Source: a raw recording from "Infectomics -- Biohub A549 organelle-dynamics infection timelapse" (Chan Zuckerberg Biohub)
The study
Live A549 human lung adenocarcinoma cells carrying fluorescent reporters are filmed over time on Mantis, a label-free and light-sheet fluorescence microscope. With this marker set the record lists dengue virus at MOI 5 (well B2) and an uninfected control (well B1), nine fields each.

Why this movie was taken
It is one field of a collection made to follow cells and organelles with and without virus; it was not chosen for what it shows and may be uneventful. This well received dengue virus, MOI 5. Top panel: fluorescence, green = H2B (nucleus), magenta = CAAX (plasma membrane). Bottom panel: label-free phase of the same field, one plane. No channel reports which cells are infected. 44 frames, 28.1 min apart, from 4 h to 24.13 h after infection (taking the archive's hours post perturbation as the first frame); 0.182 µm per pixel. Fluorescence is a projection that may not span the whole cell depth, reduced in size, shown with gamma 0.7 and fixed contrast; the brightest parts can saturate. Bleaching, drift and focus are not corrected. Fields of one well may overlap, so they are not independent replicates.

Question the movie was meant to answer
What, if anything, changes in the nuclei, plasma membranes and phase appearance of cells exposed to dengue virus over this period, and how does this compare with uninfected cells?

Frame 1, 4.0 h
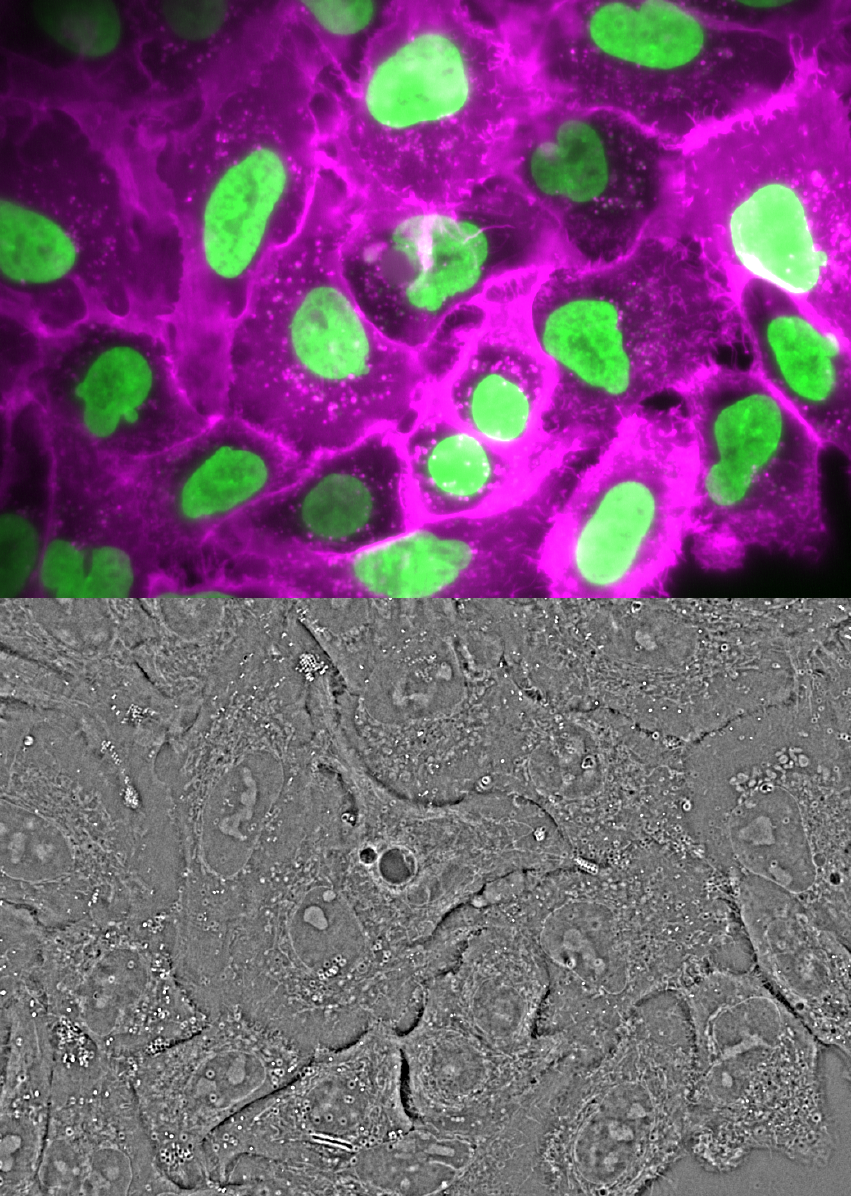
These A549 cells form a nearly confluent epithelial sheet, open only at a free edge at lower right. H2B marks their chromatin. CAAX, a lipid-anchored reporter, outlines the plasma membrane and also labels cytoplasmic puncta, probably endosomes or other vesicles carrying internalised or trafficking membrane. Phase adds nucleoli, granules and cell borders.

Dengue enters by endocytosis, and its RNA is translated and copied on remodelled ER membranes in the cytoplasm. From other work, 4 h is early, before most progeny release, so the movie asks whether later replication stress alters nuclei, membranes or survival. Nothing here identifies infected cells.

At this point the sheet looks alive and adherent: cells are spread, nucleoli are distinct, and membranes end in fine filopodia or retraction fibres. All clearly visible nuclei are in interphase. Two small, round, paired nuclei share a strongly CAAX-labelled region and may be recent daughters or one binucleate cell. Lobed and budded nuclei are common, as expected in an aneuploid cancer line, and cannot be credited to virus this early. One central nucleus is indented beside a round, phase-distinct body, perhaps a large vacuole or engulfed debris. H2B and CAAX brightness differs between neighbours, most likely reflecting reporter expression.

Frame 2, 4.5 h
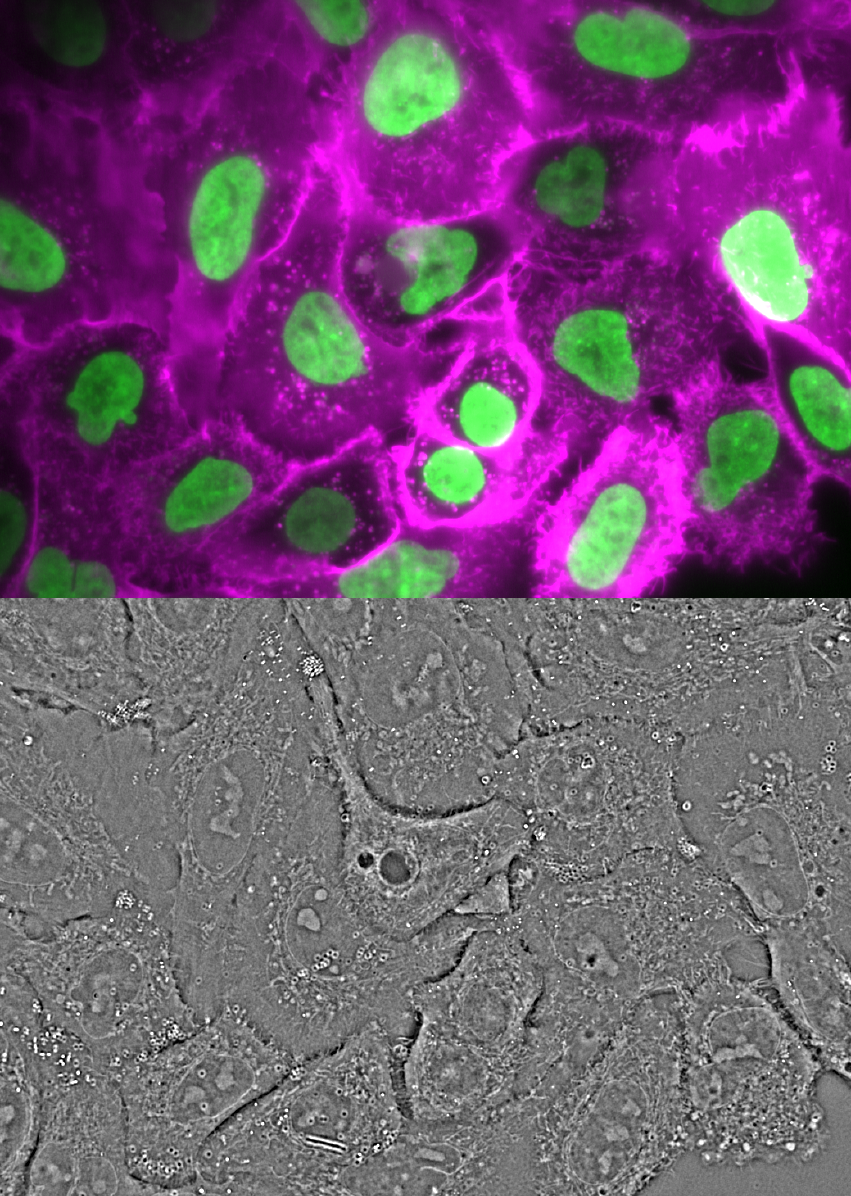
The sheet is still remodelling its contacts, with no visible mitosis or death. Around the two small round nuclei, the broad CAAX-rich margin reaching toward the vacuole-bearing cell has drawn back into narrow bands and strands that outline a small triangle. Phase shows textured, high-contrast material inside the triangle, unlike the flat bare substrate at the free edge, so it is more likely a thin protrusion or lamella than a hole. Another small opening has widened among the cells near the free edge. Actomyosin contraction and turnover of adhesions probably pull these margins in, while attached points remain as retraction fibres. Such movement is ordinary in motile A549 cells and is not a dengue signature.

The paired nuclei stay close and in interphase, and a CAAX-rich boundary runs between them. This favours two neighbouring daughter cells over one binucleate cell, although the projection could overlay membrane from another depth.

The round body still indents the central nucleus, so it is a stable structure over half an hour. Nuclear lobes and distinct nucleoli also persist, giving no sign of a sheet-wide nuclear response yet.

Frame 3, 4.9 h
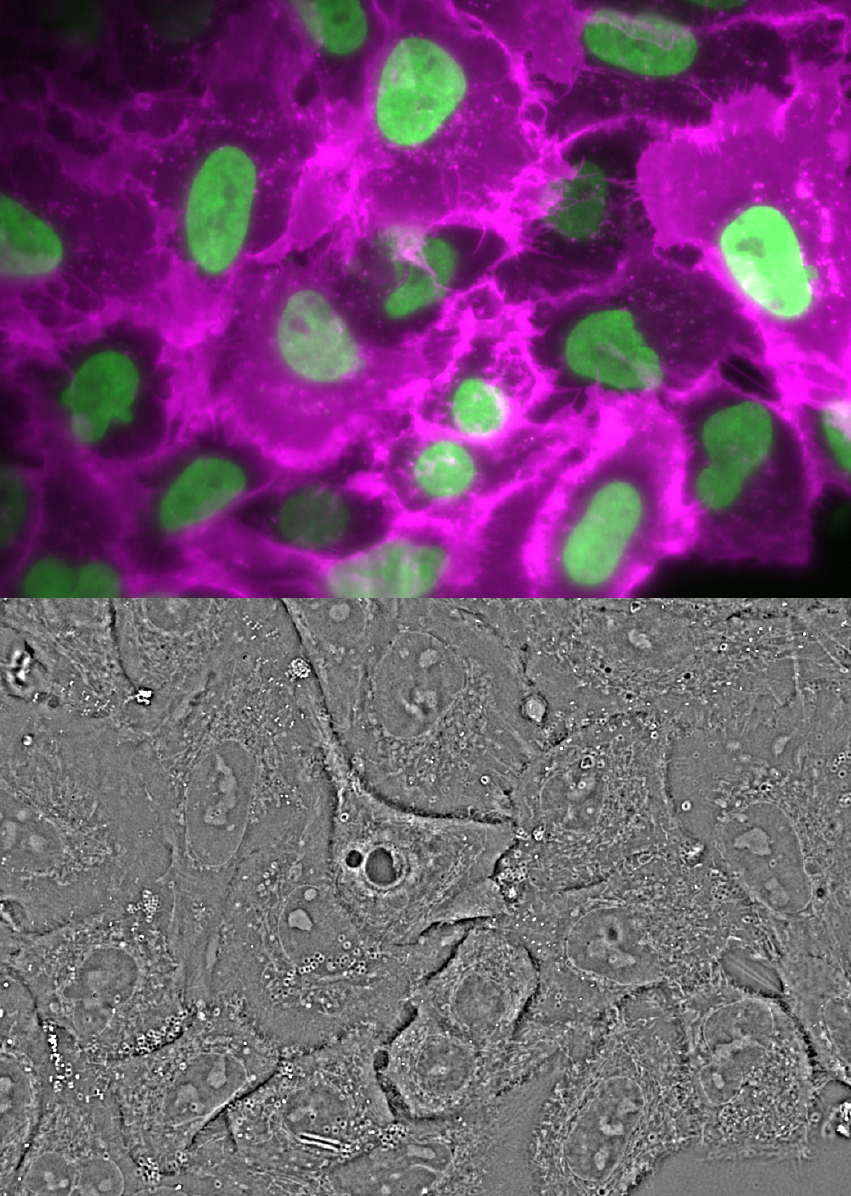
The sheet keeps reshuffling its contacts, with no mitosis or death and no new nuclear change. In phase, the triangular patch now runs on into the margin of the vacuole-bearing cell, while a dark edge separates it from the paired cells, as expected where one thin lamella overlaps or abuts another. Meanwhile a smooth wedge has opened between the paired cells and the cell beside them toward the free edge; it could be bare substrate or very thin lamella. Fine CAAX strands span the small opening nearby, probably retraction fibres still anchored as the cells pull apart. The free-edge cell now ends in a straighter margin, consistent with a lamella under tension.

CAAX now shows broad lamellae and strands running across nuclei, while puncta fade and H2B dims across the field. A shift in focus explains the puncta and strands better than simultaneous vesicle loss, and bleaching may add to the dimming, so neither should be read as a viral effect. The round body still indents its nucleus, and nucleoli remain distinct.

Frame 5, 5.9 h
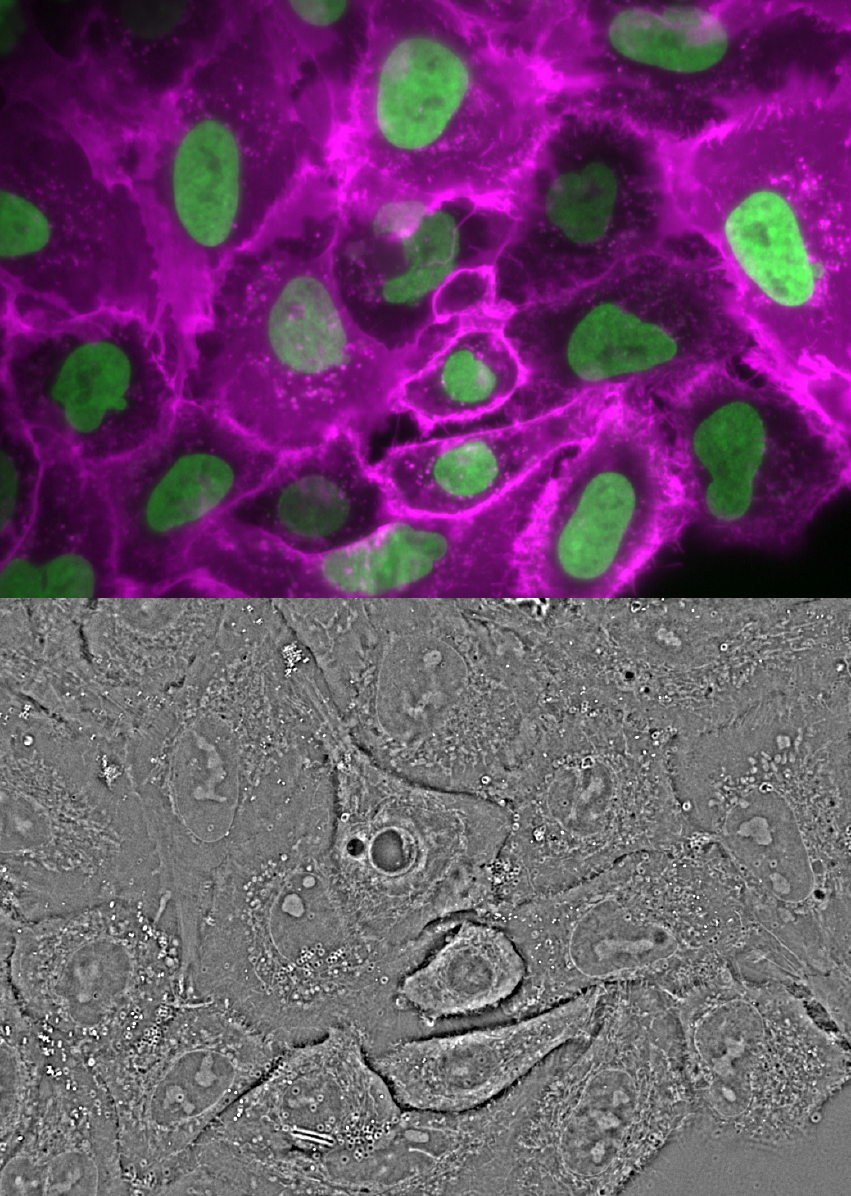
The two small-nucleus cells have come apart, which settles the earlier question: they are separate cells, not one binucleate cell. Most of the separation happened by 5.4 h, when a cleft opened between them; by 5.9 h CAAX traces a continuous membrane around each. One is compact with a thick, high-contrast margin in phase. The other has become spindle-shaped, reaching toward the free-edge cells, and the wedge beside it has largely filled. Probably their shared adhesions released under actomyosin tension while the spindle-shaped cell kept traction at its ends. Both nuclei remain smooth and in interphase, so this is neither division nor visible death.

Between the compact cell and the vacuole-bearing cell, tangled CAAX strands have resolved into a closed loop, perhaps membrane bordering a small gap or a thin protrusion.

Perinuclear puncta are visible again and strands over nuclei have faded, supporting the focus explanation for their earlier loss. The indented nucleus and nucleoli persist; nothing here points specifically to dengue.

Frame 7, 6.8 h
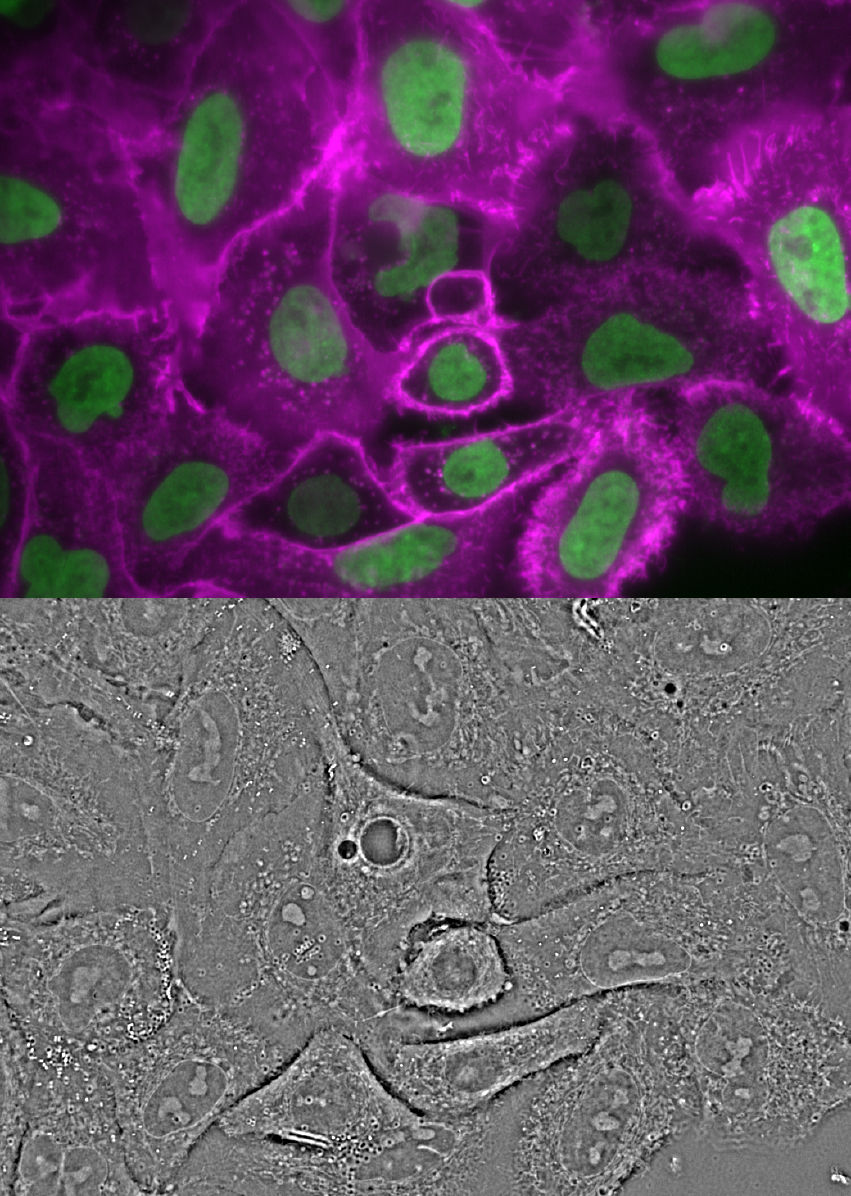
The daughter-like pair goes on separating while the cells on the far side of them slide outward, so tension is being redistributed across the sheet. The compact cell has pulled in its pointed ends and become rounder, with CAAX now a tight ring, yet its nucleus stays in interphase with no condensed chromatin. This is probably loss of adhesion and cortical contraction; early death or mitotic entry is not supported. The cleft to its spindle-shaped neighbour remains open.

The cell with the brightest H2B has moved away from the centre, leaving fine CAAX fibres or ruffles along its old margin. Near the free edge, the lobed-nucleus cell now meets its neighbour along a continuous CAAX band, closing the small holes there.

The CAAX loop persists and has grown squarer. Phase shows textured material at that spot without obvious gap edges, slightly favouring a protrusion over bare substrate. Nucleoli and the indented nucleus are unchanged; the general dimming and fewer puncta again suggest focus, perhaps with bleaching, and not a dengue response.

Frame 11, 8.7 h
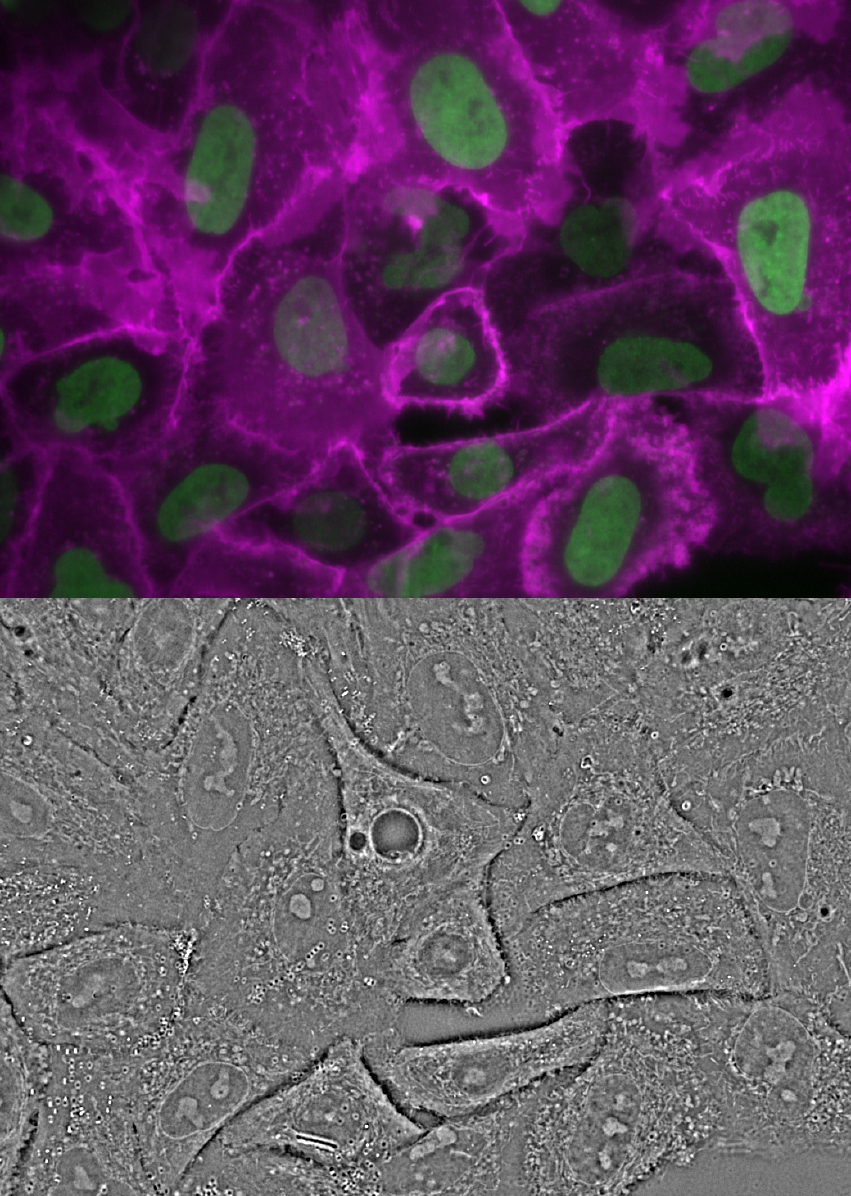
The compact cell has spread again, so its rounding was a reversible loss of adhesion and not the start of death or mitosis. Its tight CAAX ring and the neighbouring loop were still separate at 7.3 h. By 7.7 h one outline enclosed both, and by 8.7 h phase shows a flat, angular cell with its high-contrast rounded rim gone. The loop was therefore most likely this cell's own protrusion, into which actin-driven spreading carried the cell body. The cleft to its spindle-shaped former partner stays open.

The cell with the brightest H2B has moved back inward, reversing its earlier slide, and its fringe of fibres has resolved into a smooth CAAX boundary against its neighbour, probably a firmer contact. CAAX now lies across part of the lobed nucleus near the free edge, suggesting an overlapping lamella.

The indented nucleus and nucleoli persist, without visible mitosis or death. This reversible shape change looks like ordinary motility, though infection cannot be excluded.

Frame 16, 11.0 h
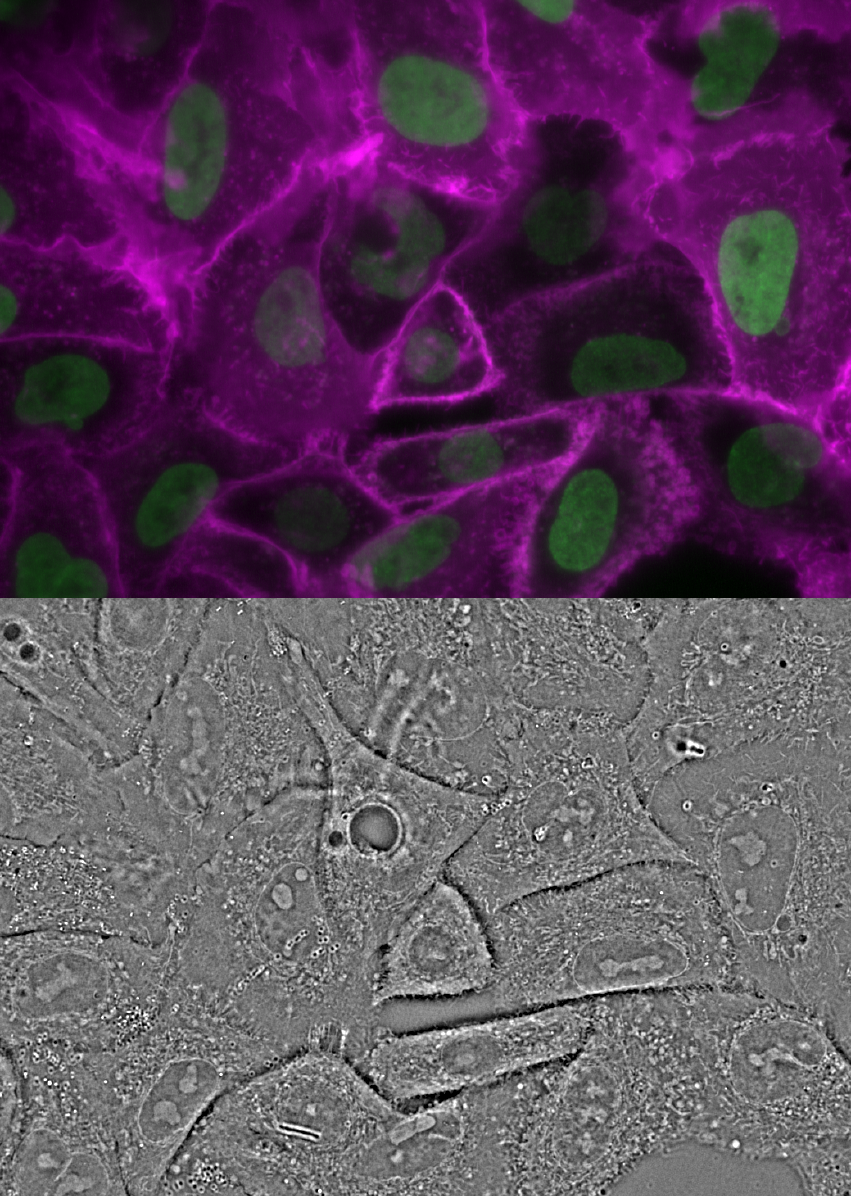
The sheet stays alive and motile, and the clearest activity is now inside the cells, as several interphase nuclei turn or reshape. The large oval nucleus above the vacuole-bearing cell swings its long axis by about 40°, nearly all of it by 9.6 h, probably by cytoskeletal force passed through the nuclear envelope. Near the free edge, the lobed nucleus holds its hanging lobe until about 10.1 h, then looks rounder, with the lobe lifted to its side. Rotation, or folding of the lobe over the main body, fits better than fragmentation.

The vacuole-bearing cell's H2B now curves around the round body as a crescent, consistent with a soft nucleus bending around a stiffer inclusion. The body's dark core has also widened, from about 6 µm across at 4.0 h to nearly 8 µm, so the compartment is probably still swelling.

The compact cell has pulled into a sharp triangle, separating along much of its border with the vacuole-bearing cell, while its former partner shortens to a blunt-ended block. Both probably reflect cortical tension between remaining anchor points.

Nucleoli remain distinct where in focus, with no visible mitosis or death; nuclear reshaping alone does not identify dengue infection.

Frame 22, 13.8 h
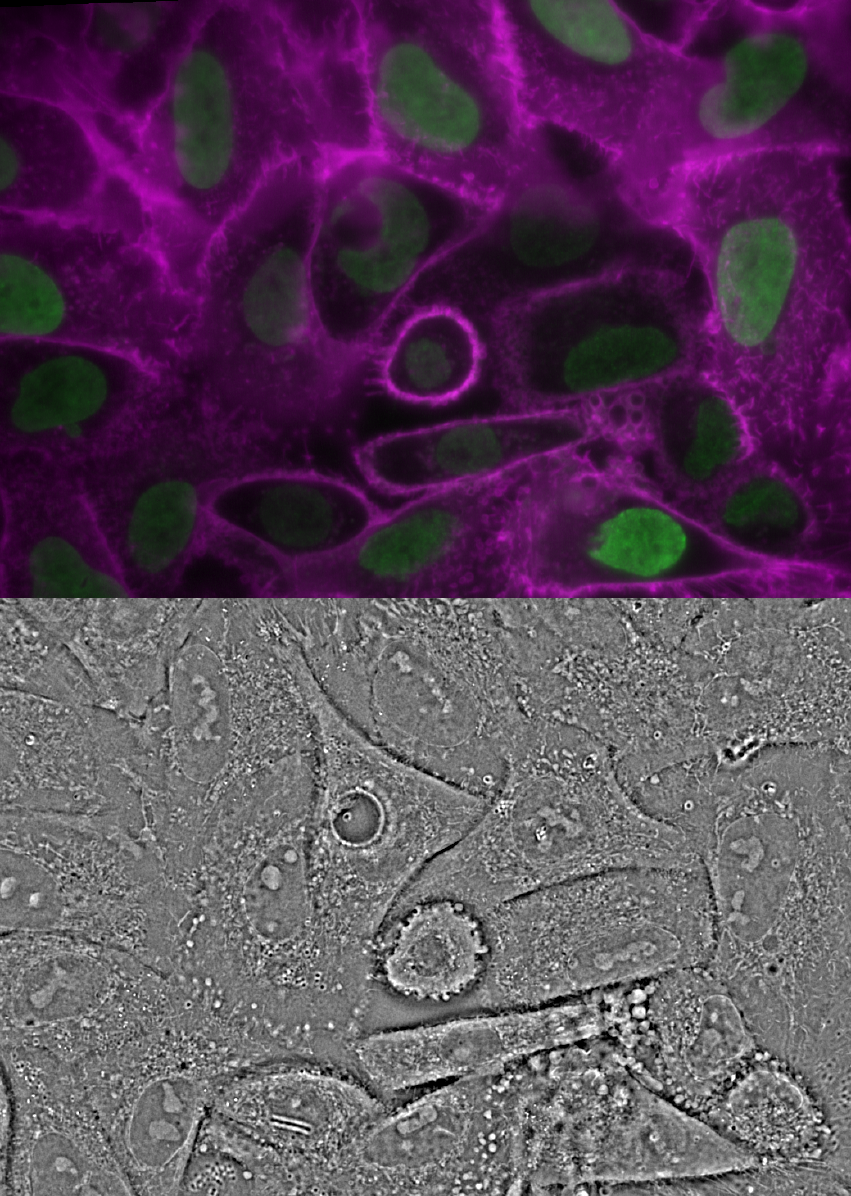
Two cells near the free edge enter mitosis, and only one clearly completes it. The oval-nucleus cell beside the spindle-shaped cell rounds up by 11.5 h, its chromosomes condensed and CAAX-labelled retraction fibres holding its old footprint. Its chromatin stays condensed for about two hours without a clear metaphase plate or anaphase. The cell's in-focus outline shrinks until 13.4 h, and by 13.8 h its chromatin is no longer visible and a cluster of CAAX-bound, bleb-like bodies lies beside its old position. Cortical blebbing can accompany mitotic exit as well as apoptosis, and a cell lifting above the focal plane would also hide its chromatin, so delayed mitosis is shown but death is not.

The lobed-nucleus cell rounds by 12.4 h, separates its chromosomes by 12.9 h, and its daughters have decondensed nuclei and are respreading by 13.8 h. Its lobed nucleus therefore did not prevent division.

A cell with bright H2B crawls in behind a CAAX-rich lamella, covering bare substrate and part of the rounded cell's place; its nucleus is notched on the side facing the blebs. The compact cell rounds again, still in interphase. One difficult mitosis beside one successful division shows no uniform dengue effect.

